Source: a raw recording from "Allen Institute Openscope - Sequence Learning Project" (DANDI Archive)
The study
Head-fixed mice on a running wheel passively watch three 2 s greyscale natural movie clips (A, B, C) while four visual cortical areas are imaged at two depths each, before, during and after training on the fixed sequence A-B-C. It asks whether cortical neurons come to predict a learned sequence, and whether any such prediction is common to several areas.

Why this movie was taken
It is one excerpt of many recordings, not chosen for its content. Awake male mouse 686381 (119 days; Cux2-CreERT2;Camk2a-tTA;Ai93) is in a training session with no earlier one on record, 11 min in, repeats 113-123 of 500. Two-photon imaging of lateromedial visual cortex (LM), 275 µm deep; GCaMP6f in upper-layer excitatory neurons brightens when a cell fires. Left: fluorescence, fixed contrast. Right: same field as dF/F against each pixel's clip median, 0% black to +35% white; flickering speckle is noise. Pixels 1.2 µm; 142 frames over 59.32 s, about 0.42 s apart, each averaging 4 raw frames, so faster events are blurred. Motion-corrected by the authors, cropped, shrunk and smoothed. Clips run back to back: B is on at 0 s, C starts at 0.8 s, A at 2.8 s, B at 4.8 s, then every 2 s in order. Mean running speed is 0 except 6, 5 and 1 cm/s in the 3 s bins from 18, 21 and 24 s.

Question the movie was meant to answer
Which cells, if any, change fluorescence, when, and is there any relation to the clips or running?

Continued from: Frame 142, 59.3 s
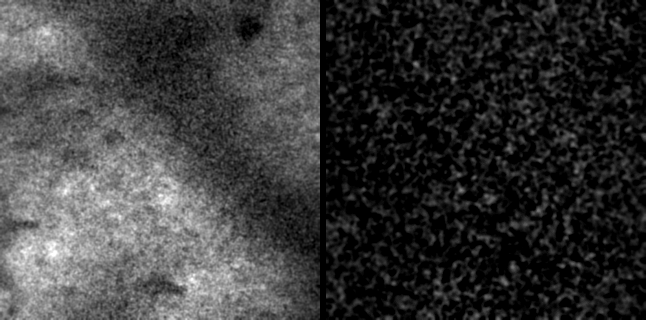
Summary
Upper-layer LM neurons integrate feedforward, recurrent and feedback input. Their spikes admit calcium, and GCaMP6f reports it with a lag. Over the minute most fired sparsely: one cell or a small group brightened within a 0.4 s sample and usually faded over the next one or two, as brief bursts followed by calcium clearance would. A few cells came back at fixed stages of the clips. One neuron fired around eight of ten C-to-A switches (2.9, 14.7 to 15.1, 21.0, 26.9, 32.8, 38.7 to 39.1, 45.0 and 50.9 s), missing those at 8.8 and 56.9 s. A cell beside the upper vessel shadow fired late in C at 8.4, 14.7, 20.6, 38.3 and 44.6 s, and weakly at 26.5 s. A neighbour of the first joined at 8.8, 14.7, 38.7 and 50.9 s. The neuron active at 0.0 s fired again in B at 6.3 and 18.1 s. During the running period, 18 to 24 s, more cells than usual burst in turn, several of them not seen at rest. A diffuse signal was low late in every A and up in nearly every B.

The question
Yes for the clips. Several cells change fluorescence at a repeated stage of the A-B-C cycle, most clearly the switch neuron, and tests at other periods show no such locking. Running is not needed: that neuron fired at rest on most passes. Running may have added other cells at 18 to 24 s, but one run in 3 s bins cannot establish this. Averaging blurs whether the switch neuron fires to the end of C or the start of A, and this movie alone cannot test prediction. Two other excerpts of the same mouse and matching field help. Four days later, a cell at the same place fired at all ten C-to-A switches. Thirteen days later, with clips and grey in random order, it fired at the end of all eight C clips, whether C, A, B or grey followed, and not at the start of A after grey. It therefore follows the last images or the ending of C, not A's onset, and does not need A to come next. Whether training changed it is not shown.

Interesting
First, the switch neuron looks like a stable, selective response to one moment of a clip that could be mistaken for prediction of A. Confidence in the clip link is high; late images versus clip offset is open. Freezing or cutting C before its end, with faster imaging, would decide.

Second, neighbouring somata fired together at the switch at 14.7, 38.7, 45.0 and 50.9 s, with changing partners. Shared visual input or local recurrent connections could do this; the co-activity is secure, its cause a guess. Trial-shuffled correlations, then optogenetic stimulation of single cells, would test it.

Third, the diffuse signal follows the clips, but it changes about as much inside a vessel lumen as in labelled tissue, and follows clip identity in the random-order session too. Light from the stimulus screen reaching the detector is therefore the likeliest main source, with at most a smaller neuropil part. Its dips at 20.6 and 21.5 s resemble those at rest and are not evidence for inhibition by running. Recording with the laser off, or correlating it with clip luminance, would test this.

